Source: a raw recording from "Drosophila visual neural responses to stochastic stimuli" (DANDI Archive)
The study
The authors altered ion channel expression in single cell types of the Drosophila motion-detection circuit and imaged neurons in living flies viewing visual stimuli, to ask how the timing of excitatory and inhibitory inputs bears on the speed tuning of motion detection. Tm3 is an excitatory medulla input to the direction-selective T4 cells.

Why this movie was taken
The collection compares Tm3 activity in control flies, flies overexpressing the potassium channel slowpoke in Tm3, and flies with slowpoke RNAi in Tm3. This is a female overexpression fly (Tm3_GC6f_slo). Single grey panel: GCaMP6f in Tm3 neurons of the optic lobe, brighter as calcium rises. Excitation 930 nm. The clip lasts 59.69 s (195 frames, about 0.31 s apart), from raw frames 4707-5486 of 11577, 4 averaged per frame; times assume the stated 13 Hz, though the series header says 3 Hz. Averaging can hide fast changes. Frames appear already motion-corrected (black margins or jumps possible); 1 px smoothing, fixed contrast, no bleaching correction stated. Scale, orientation and the stimulus shown are not recorded; horizontal stripes or uniform flicker are probably stray stimulus light.

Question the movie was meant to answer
Does Tm3 fluorescence change over the minute, and if so where, when, and in what pattern across the field?

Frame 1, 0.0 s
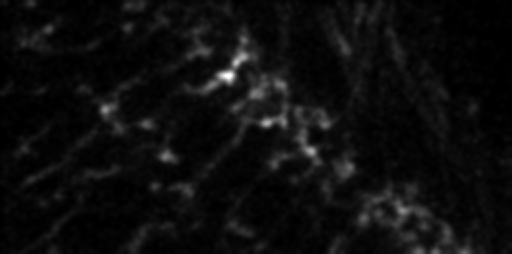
Tm3 neurons are columnar cells carrying brightness-increment (ON) signals through the medulla. From other work, their dendrites receive strong input from L1, whose glutamate inhibits them, so brightening relieves that inhibition and depolarizes Tm3. Calcium then enters through voltage-gated channels, and cholinergic terminals in layer M10 excite T4 dendrites, while the axon continues to the lobula. T4 compares inputs with different timing, so Tm3 kinetics could affect speed tuning. Slowpoke is a calcium-activated potassium channel; overexpressing it should add repolarizing current and might shorten or shrink responses, but one fly without a control cannot test that.

Here, thin, roughly parallel neurites with scattered swellings lead toward an oblique band of knotted, ring-like arbors. I read these as axons crossing the medulla to their proximal terminals, probably M9–M10, and the faint bundles beyond as axons heading for the lobula; without recorded orientation, this is tentative. GCaMP6f is uneven: one varicosity at the edge of the band is brightest, several boutons are moderate, and connecting neurites are dim. That could reflect local calcium, but also the amount of indicator or membrane in the focal plane. A single frame cannot separate rest from response; this is the baseline for comparison.

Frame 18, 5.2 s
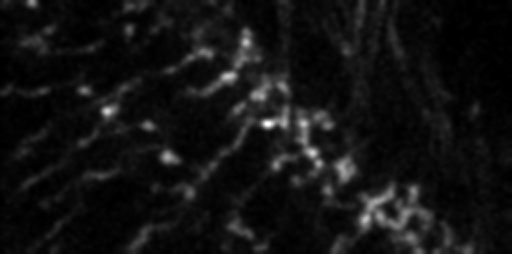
Tm3 calcium rises briefly, falls, and then recovers across many columns at once. After a dip at 0.3 s, GCaMP6f brightens through most of the terminal band and several axonal varicosities at about 1.2 s, while the far arbor cluster hardly joins in. It then dims to a low near 3.4 s, begins to return by 4.3 s, and by 5.2 s exceeds the starting level in several band boutons and in the far cluster. A shared drive is the likeliest neural cause: wide-field luminance changes altering L1 inhibition of many Tm3 cells together, or a change in the fly's state. Without the stimulus record, these cannot be separated.

The cells are not fully in step. The varicosity that was brightest at the start loses over 40% of its signal by 0.3 s, regains most of it at 1.2 s, and then stays below its first level while its neighbours rebound, so my baseline probably caught it during a transient. The far cluster also changes shape slightly as it brightens, so a small focus shift may contribute, although the dimming and recovery span widely separated neurites.

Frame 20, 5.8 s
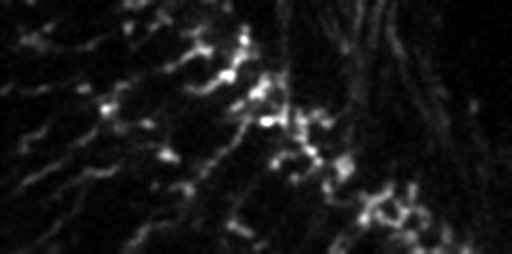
Calcium keeps rising across the Tm3 field, most steeply in one group of neighbouring terminals. In the part of the band nearest the faint axon bundles' entry, GCaMP6f brightens stepwise over about 0.6 s in several boutons and in the short neurites joining them, gaining roughly 80% in the two main ones. Incoming axons gain about a third, and the far arbor cluster, which had risen earlier, adds only about 15%.

The medulla is retinotopic, so adjacent columns sample adjacent points in visual space. The unequal rise could therefore mean that brightening reached one patch of the visual field later, or that these columns responded more strongly or more slowly to a shared input. Calcium may also accumulate more in terminals, where calcium channels are typically concentrated, than in thin axons. A slight focus shift could contribute, since one small branch within this group fades as its neighbours brighten, but the successive gains in several boutons favour a real calcium rise.

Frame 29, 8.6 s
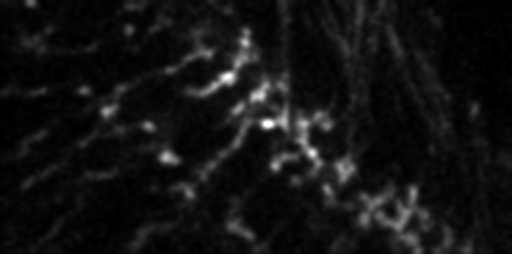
Tm3 calcium does not keep climbing. The terminals waver for about two seconds, and by 8.6 s GCaMP6f is lower across much of the field. The large bouton in the group that had been rising brightens around 7.4 s, dips at 7.7 s, returns at 8.0 s, then falls along with its connecting neurites. A neighbouring arbor weakens from 6.8 s and partly recovers at 8.0 s. The final fall also reaches the far arbor cluster and several incoming axons, while one compact bouton stays near the display ceiling, where changes could be hidden.

A common drop in excitatory drive could produce this, with pumps and buffers clearing calcium as entry slows; added slowpoke current might hasten it, but this fly alone cannot show that. Arbor outlines soften and shift between these times, so focus changes probably explain part of the wavering. Since swings of similar size recur here, my case for a distinct regional response at 5.8 s is weaker.

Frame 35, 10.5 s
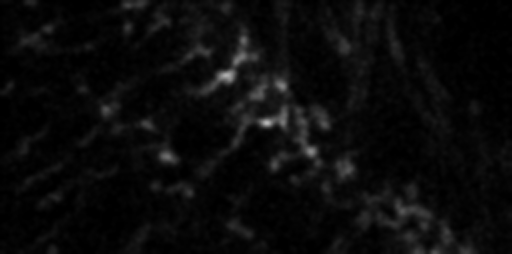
Tm3 calcium rises briefly, then falls in a staggered order along the terminal band. GCaMP6f brightens in many band terminals at 9.2 s, but the far arbor cluster does not join in fully and is already fading by 9.5 s. The middle terminals decline from about 9.5 s, whereas the large bouton and its neurites nearest the axon bundles' entry stay bright until 10.2 s and drop only at 10.5 s. By then the compact bouton has also left the display ceiling.

This staggering restores some support for regional differences: neighbouring columns may be losing drive at different times as light changes across their part of visual space, or their calcium may be cleared at different rates. GCaMP6f typically decays within a few hundred milliseconds, so the roughly one-second decline probably reflects waning input as well as indicator decay. The last step is less certain, because arbor shapes change and other axon segments appear, suggesting a focus shift.

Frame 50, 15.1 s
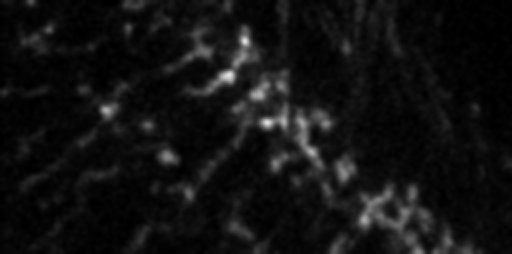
Tm3 neurons pass through a second field-wide calcium trough and then recover strongly. GCaMP6f falls in terminals and incoming axons until about 12.0 s, stays low through 13.5 s, rises clearly by 14.2 s and is much brighter by 15.1 s, including in the far arbor cluster. A low phase of at least 1.5 s outlasts typical GCaMP6f decay, so excitatory drive probably stayed weak before returning, perhaps as sustained dimming gave way to brightening and L1 inhibition eased.

The rebound is shared but uneven: the large bouton and its neurites are well up by 14.2 s, whereas the compact bouton makes most of its gain afterward. One nearby bouton changes comparatively little, which argues against a simple change in laser power. Arbor outlines are largely preserved through the rise, so focus shift is a poorer explanation here than for earlier wavering. The continued fall after 10.5 s also supports a real calcium decline then. Two dips resemble each other, but cannot establish a rhythm.

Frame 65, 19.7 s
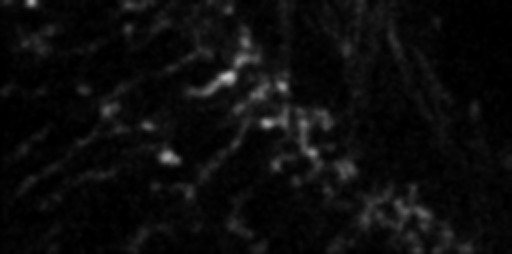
Tm3 calcium peaks across much of the field at about 16.0 s, eases over the next three seconds, rebounds briefly at 19.1–19.4 s, then falls sharply by 19.7 s. The late rebound is strongest in the large bouton, whose GCaMP6f more than doubles from 18.8 to 19.4 s to its highest level since the trough, while the far arbor cluster gains only a little and is already fading at 19.4 s. Most of the terminal band then loses about a third or more within 0.3 s, fast enough for indicator decay after a shared loss of drive. In other work Tm3 responds rather transiently to a light step [PMC6845231], so several seconds of elevation with a late second rise probably reflect repeated or varying input rather than one brightening.

Not every terminal follows. The compact bouton stays strong through 18.2 s while its neighbours decline, and an isolated varicosity among the incoming axons is dim at 18.2–18.8 s, jumps up with the large bouton, and remains brighter than most neurites through the final fall. This suggests column-specific input or slower local clearance, although altered axon and arbor outlines at 19.7 s mean focus shift may exaggerate both the drop and these differences.

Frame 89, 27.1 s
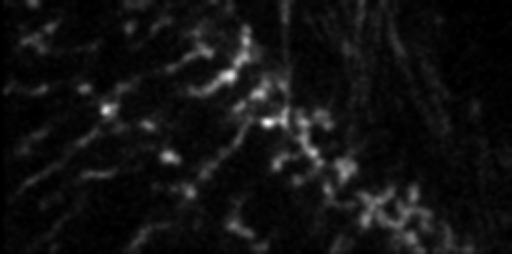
Tm3 terminals enter a third shared calcium trough, then recover more gradually than before. GCaMP6f keeps falling from 19.7 s and is low across the band, far arbor cluster and incoming axons from about 20.6 to 24.0 s. The far cluster and neighbouring branch nodes begin to rise at 24.3 s, most of the band follows by 24.9 s, and the climb continues to 27.1 s. Over three seconds at low calcium suggest that excitatory drive stayed weak, probably through renewed L1 inhibition, before a wide-field brightening or state change restored it. The continued fall after 19.7 s favours a real calcium decline over focus shift alone.

The isolated varicosity that seemed spared at 19.7 s has dimmed by 20.9 s, so it probably lagged the shared fall rather than following independent input. Recovery is uneven: a compact bouton on the band rebounds to near the display ceiling, while a neighbour that held its signal longer into the trough gains little and changes shape, so focus may contribute there. Three troughs roughly 9–10 s apart hint at recurring drive, but do not yet prove periodicity.

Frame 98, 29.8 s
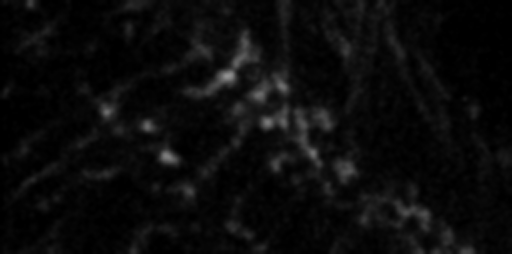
Tm3 calcium dips slightly, surges across many columns, then collapses. GCaMP6f is lower at 27.7 s, returns by 28.0 s and climbs sharply by 28.3 s in band terminals, incoming axons and the far arbor cluster. It remains high at 28.9 s, before falling below its 27.1 s level in most of these by 29.8 s. The quick, shared rise fits a renewed release from L1 inhibition, although a state change remains possible.

The fall is staggered. The far cluster has dimmed strongly by 29.5 s while the large bouton stays near the display ceiling, then drops within the next 0.3 s. This repeats the order seen around 10 s, suggesting that far columns lose drive first, or that the large bouton clears its calcium more slowly. The faint axon bundles dim too, by about a third from 28.9 s, nearly as much as the incoming axons, so they probably share the calcium signal; altered arbor outlines at 29.8 s suggest that some focus shift adds to it. This steep fall comes about 10 s after those near 10 and 19.7 s, which supports a recurring drive.

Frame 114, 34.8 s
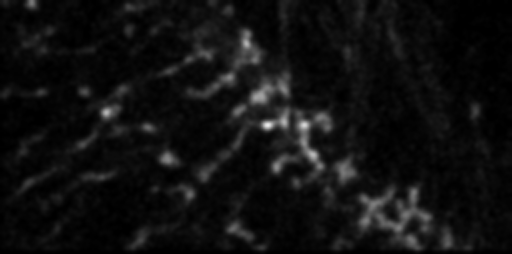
Tm3 neurons fall into a fourth shared calcium trough, then rebound within about a second. GCaMP6f declines across band terminals and incoming axons by 31.4 s, is lowest around 33.8–34.2 s, and by 34.8 s is strongly up in both and in the far arbor cluster. A common return of excitatory drive, probably release from L1 inhibition or a state change, fits this best. The far cluster nearly triples while the large bouton gains less than half, too unequal for a change in laser power.

The trough is interrupted at about 32.3 s, when the branch nodes of the elongated arbor and the hooked branch beside them partly recover while the large bouton goes on dimming and the far cluster gains only slightly; this probably reflects weak input to a few columns. In the rebound, the compact bouton and the branch nodes gain early, whereas the large bouton is still below its 29.8 s level at 34.8 s, so that column lags here as it did when calcium fell. The far cluster's sharper outline suggests that focus adds to its gain.

Steep falls near 10, 20 and 30 s have each led into a trough, although four troughs with smaller swings between them still do not prove a rhythm.

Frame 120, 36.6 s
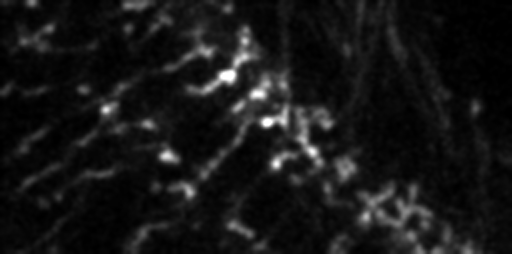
Calcium keeps building in one Tm3 terminal while the shared rebound levels off elsewhere. The bouton nearest the axon bundles' entry, probably the large bouton followed earlier, changes little at 35.1 s, then GCaMP6f climbs through it from 35.4 s to the display ceiling by 36.6 s. The neurites on both sides brighten with it, so the rise probably reflects depolarization of that terminal branch rather than a change confined to one swelling. Its neighbour brightens by 35.4 s and then wavers, the compact bouton is already at the ceiling, and the far arbor cluster eases after 35.1 s.

Later or longer excitation of that column is a likely cause, perhaps as brightening reached its part of visual space; slower clearance or local calcium entry could also contribute. The hooked branch and several incoming axons brighten mainly at 36.6 s, when the axon bundles also look crisper, so focus may inflate that last step. The bouton's earlier, progressive rise, with its outline preserved, is better evidence for calcium and again shows columns responding unequally.

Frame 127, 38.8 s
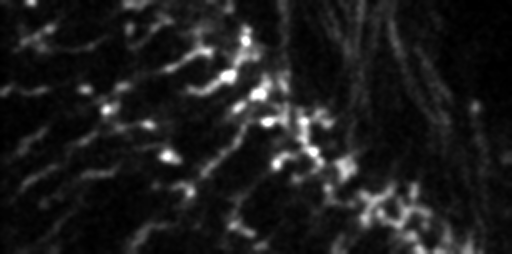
Tm3 calcium climbs further over the next two seconds, reaching its highest level so far across the field instead of entering a trough. GCaMP6f in the large and compact boutons stays near the display ceiling, so gains there may be hidden, but most other structures brighten: a swelling farther along the large bouton's arbor by 37.2 s, the middle bouton through 38.8 s, a branch node farther along the band mainly at 38.5–38.8 s, and the far arbor cluster by over a third, mostly by 37.2 s.

Calcium has now been elevated since about 34.8 s, too long for one brief input with GCaMP6f decay, so excitatory drive is probably sustained or repeated. A second, stronger brightening, or raised excitability from a change in the fly's state, could lift all columns together, with smaller local differences in timing. The faint axon bundles also brighten by about half and look clearer at 38.8 s. They may carry the same calcium signal, but better focus could add to the late gains; those in arbors that keep their outlines are better evidence for calcium.

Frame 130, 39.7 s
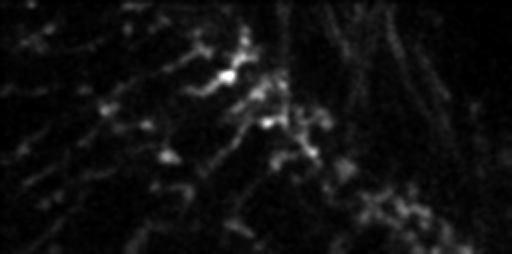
Tm3 neurons lose their sustained calcium elevation abruptly, after roughly five seconds. GCaMP6f barely changes by 39.1 s, then fades by 39.4 s in the far arbor cluster, the hooked branch and many incoming axons, and falls steeply through nearly all of the terminal band by 39.7 s. A drop this fast and widespread is close to GCaMP6f decay after excitatory drive stops, perhaps as dimming renews L1 inhibition; added slowpoke current might hasten repolarization, but this fly alone cannot show it.

The large bouton stays at the display ceiling with its adjoining neurites still bright, and the compact bouton keeps about two thirds of its signal, while the far cluster and the swelling farther along the large bouton's arbor lose about half. The far cluster again leads and the large bouton lags, as around 10 and 29 s, so this order looks reproducible. It could reflect later loss of input, slower local clearance or simply a higher starting calcium level, since saturation hides early decline. The axon bundles dim by about two fifths, much like the terminals, so they appear to share the loss; softened arbor outlines at 39.7 s suggest focus may deepen the last step.

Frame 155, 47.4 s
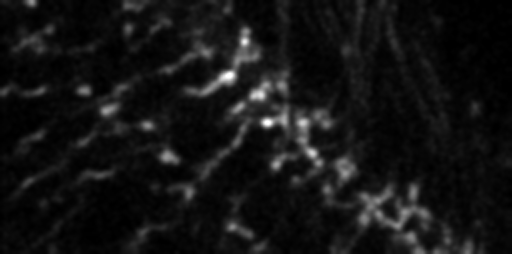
Tm3 neurons pass through a fifth shared calcium trough, shallower and reached more slowly than earlier ones, and then recover. GCaMP6f rebounds briefly at 40.0 s, falls across terminals and incoming axons by 40.9 s, reaches its low phase only by 42.5 s, and starts back at 44.3 s; it is high by 46.2 s and mostly sustained, with fluctuations, to 47.4 s. The large bouton delays its fall most: it flares at 41.5 and 42.2 s while the far arbor cluster fades, then drops sharply by 42.5 s. Because calcium had climbed unusually high before this fall, slow clearance or lingering excitation in that column are both plausible. Recovery about 10 s after the last still points to a recurring drive, probably a repeating light sequence acting through L1, though an internal rhythm is not excluded.

Recovery is staggered: the far cluster more than doubles by 44.6 s and the compact bouton by 44.9 s, when the large bouton is at its dimmest, and it returns only by 45.5–46.2 s. Because it lags on this rise as well as on earlier falls, saturation alone looks insufficient; later input to that column, perhaps from its place in visual space, or slower calcium kinetics fits better. Arbor outlines differ somewhat at 43.7 s, so focus may deepen that low point.

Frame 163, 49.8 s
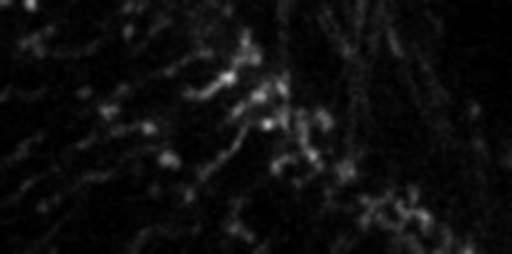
Tm3 terminals hold their calcium for about another second, dip, surge once more, and then lose it in the same order as before. GCaMP6f is strong around 48.3 s in the middle bouton and branch nodes of the band, and falls in nearly all terminals by 48.6–48.9 s. At 49.2 s it rebounds across the band and incoming axons, most of all in the large bouton, which almost doubles in 0.3 s, and in two axonal varicosities, whereas the far arbor cluster gains little. By 49.5 s the far cluster is clearly dimmer and the nodes are falling, while the large and compact boutons and the varicosities stay high and drop only at 49.8 s. The late surge resembles the one just before the fall at 19.7 s, so a brief further excitation probably precedes the loss of drive. Unequal falls argue against a laser-power change and favour drive leaving columns at different times, or slower clearance in some. The far cluster changes outline by 49.5 s, so focus probably exaggerates its loss.

Steep falls now cluster near 10.5, 19.7, 29.8, 39.7 and 49.8 s, so calcium recurs at roughly 10 s, if the 13 Hz timing is right. A repeating stimulus is the likeliest cause, though its record is missing.

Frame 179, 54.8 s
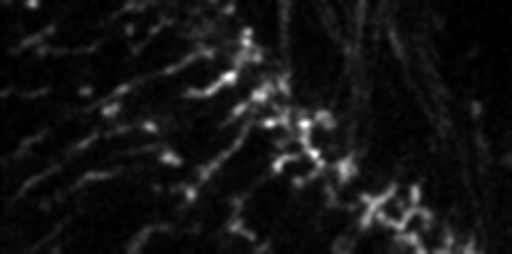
Tm3 neurons go through a sixth shared calcium trough, again interrupted by a partial recovery, then rebound. GCaMP6f falls further across terminals and incoming axons by 50.8 s, then partly recovers from 51.1 to 52.3 s, in the band, in the incoming axons and, this time, in the far arbor cluster as well. The large bouton and its neurites keep more of this gain than the rest. Signal sinks again by 53.8 s, when the far cluster is at its faintest, begins to return at 54.2 s, and is strongly up nearly everywhere by 54.8 s.

Rebounds at about 34.8, 44.9 and 54.8 s suggest that a strong brightening, probably relayed through L1, repeats every 10 s. The partial recoveries are less regular: around 32 s the branch nodes led, around 42 s the large bouton did while the far cluster faded, and now most structures take part. They may therefore reflect weaker, varying input, spontaneous activity or small focus changes rather than a fixed part of the sequence.

The large bouton holds some signal while the far cluster fades, and is already partly bright when the cluster rebounds. It still completes its rise later than the far cluster, but by less than in the previous cycle, so its delay is not fixed. Sharper arbors and axons at 54.8 s suggest that focus adds to the rebound.

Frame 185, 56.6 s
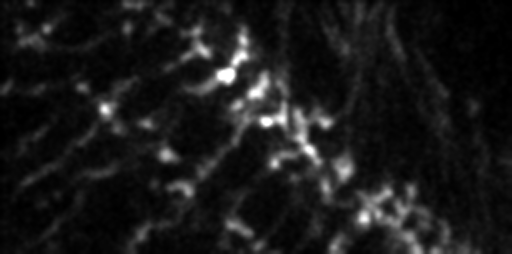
Tm3 terminals hold the high calcium reached at 54.8 s, and calcium builds further in the large bouton while many other terminals gain less. Apart from one brief shared dip at 55.7 s, GCaMP6f stays elevated, and from 56.0 s the large bouton reaches the display ceiling and looks broader. The compact bouton and its middle neighbour also gain, and a varicosity among the incoming axons brightens at 56.0 s and stays bright. The far arbor cluster recovers from the dip to about its earlier level, with a further small gain at 56.6 s. The large bouton climbed late like this at 36.6 s, two cycles earlier, so repeated excitation of that column, or slower local clearance, probably follows the shared rebound.

The last step is less certain. At 56.6 s the neurite on one side of the large bouton brightens while the other fades, and axon branches and the far cluster change outline, so a focus shift probably redistributes the signal. The bouton's gain by 56.0 s, with its outline largely kept, is better evidence for calcium.

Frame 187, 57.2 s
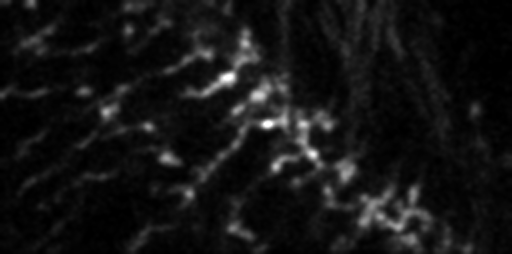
Tm3 calcium drops by about a quarter from its high phase, without the full collapse that ended earlier cycles. After a last high frame at 56.9 s, GCaMP6f is lower by 57.2 s in the large bouton, its middle neighbour, the incoming axons and the far arbor cluster, while the compact bouton stays bright, near the display ceiling, where part of a decline could be hidden. Excitatory drive has probably weakened rather than stopped. Similar easing followed the peak at 16.0 s, but calcium was sustained around 37 and 47 s, so this is not a consistent feature of each cycle.

Focus explains part of the change. The large bouton narrows as its neurite toward the incoming axons sharpens and brightens by 56.9 s, while its other side fades; the axon varicosity that had been bright dims as thin axons nearby become clearer. This partial reversal suggests that focus contributed more than I allowed to the large bouton's late gain at 56.0–56.6 s.

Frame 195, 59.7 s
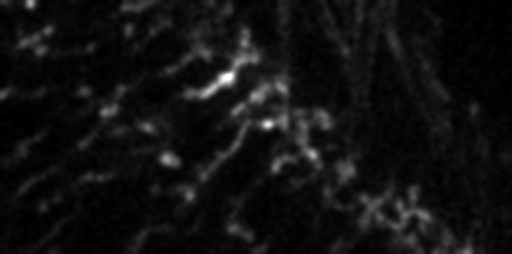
Tm3 terminals hold their calcium for about two more seconds, then begin losing it on the expected 10 s schedule. GCaMP6f in the large bouton climbs again from 58.2 s and stays at the display ceiling through 59.4 s, while its middle neighbour is strong at 58.8–59.4 s. The far arbor cluster is already fading by 59.4 s. By 59.7 s the band terminals and many incoming axons have dimmed, with the large bouton still brightest. The faint axon bundles stay visible, which argues against a laser-power change, although the middle arbor's altered outline suggests some focus shift.

This sixth steep fall repeats the order of far cluster first and large bouton late, so a repeating stimulus that withdraws excitation, probably through renewed L1 inhibition, remains the best explanation. The easing at 57.2 s was therefore a small fluctuation within the high phase, not a gentler ending. The clip stops before the next trough, and slowpoke's contribution cannot be judged without controls.

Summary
Tm3 neurons relay brightening through the medulla. From other work, light reduces L1's glutamate inhibition, so Tm3 depolarizes, calcium enters, and its cholinergic M10 terminals excite T4 [PMC6845231, PMC5435463]. GCaMP6f reports that calcium here in incoming axons and a band of arbors, probably M9–M10 terminals.

Calcium rose and fell together across many columns in a cycle of about 10 s. It began to recover near 4.5, 14.3, 24.3, 34.5, 44.3 and 54.4 s, stayed raised with fluctuations for several seconds, then fell steeply near 10.5, 19.7, 29.8, 39.7, 49.8 and 59.7 s. The highest level came near 38.8 s. Brief partial recoveries interrupted some low phases, near 1.2, 32.3, 42 and 51–52 s, but not those near 12 and 22 s, and in different terminals each time. A repeating light sequence acting through L1 is the likeliest driver. One control and two slowpoke-RNAi recordings of the same collection show the same period, and the RNAi recordings also match this fly in timing relative to the start of recording, which an internal rhythm would not predict. Terminals were not identical: the far arbor cluster led the large bouton both when calcium fell and when it rose. Slowpoke's effect cannot be judged from this fly.

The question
Yes, though the cause is inferred. Tm3 fluorescence changes in a widely shared, repeating pattern, roughly two- to three-and-a-half-fold between low and high phases in most terminal arbors and about twofold in incoming axons and in the faint axon bundles. Recoveries at 15.1, 34.8 and 54.8 s and falls at 39.7, 49.8 and 59.7 s show it best. The 49.8 s and 59.7 s falls also show the large bouton outlasting the far cluster. Focus shifts and display saturation make individual bouton differences less certain. The stimulus record is missing. If the header's 3 Hz were correct, the period would be about 43 s and my decay-rate arguments would fail.

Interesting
1. The far cluster reached half its fall about 0.4–1 s before the large bouton in most of the measured cycles, and much earlier around 40 s; it also led on every rise, by 0.1 to 1.2 s. A lag in both directions could reflect visual-field position, or slower calcium kinetics in the large bouton. Fairly sure of the order, unsure of the cause. Test: map each terminal's receptive field, then compare rise and decay after a full-field flash.

2. Calcium surged briefly just before the falls at 19.7 and 49.8 s, most strongly in the large bouton and an isolated axonal varicosity, while the far cluster barely joined. Some columns may receive an extra late input, or respond more strongly to a shared one. Moderately sure of the events, unsure of the cause. Test: align the signals to the stimulus and vary contrast, while imaging several focal planes.

3. Calcium stayed raised for about five seconds per cycle, although Tm3 responds transiently to a 5 s flash in other work [PMC6845231]. A control recording from this collection stays raised for a similar part of its 10 s cycle, so slowpoke overexpression is not needed to explain this. A high phase containing repeated or varying light input is more likely; slow calcium clearance could add. Fairly sure of the elevation, if 13 Hz is right. Test: present single light steps to control, overexpression and RNAi flies, with voltage and calcium imaging.

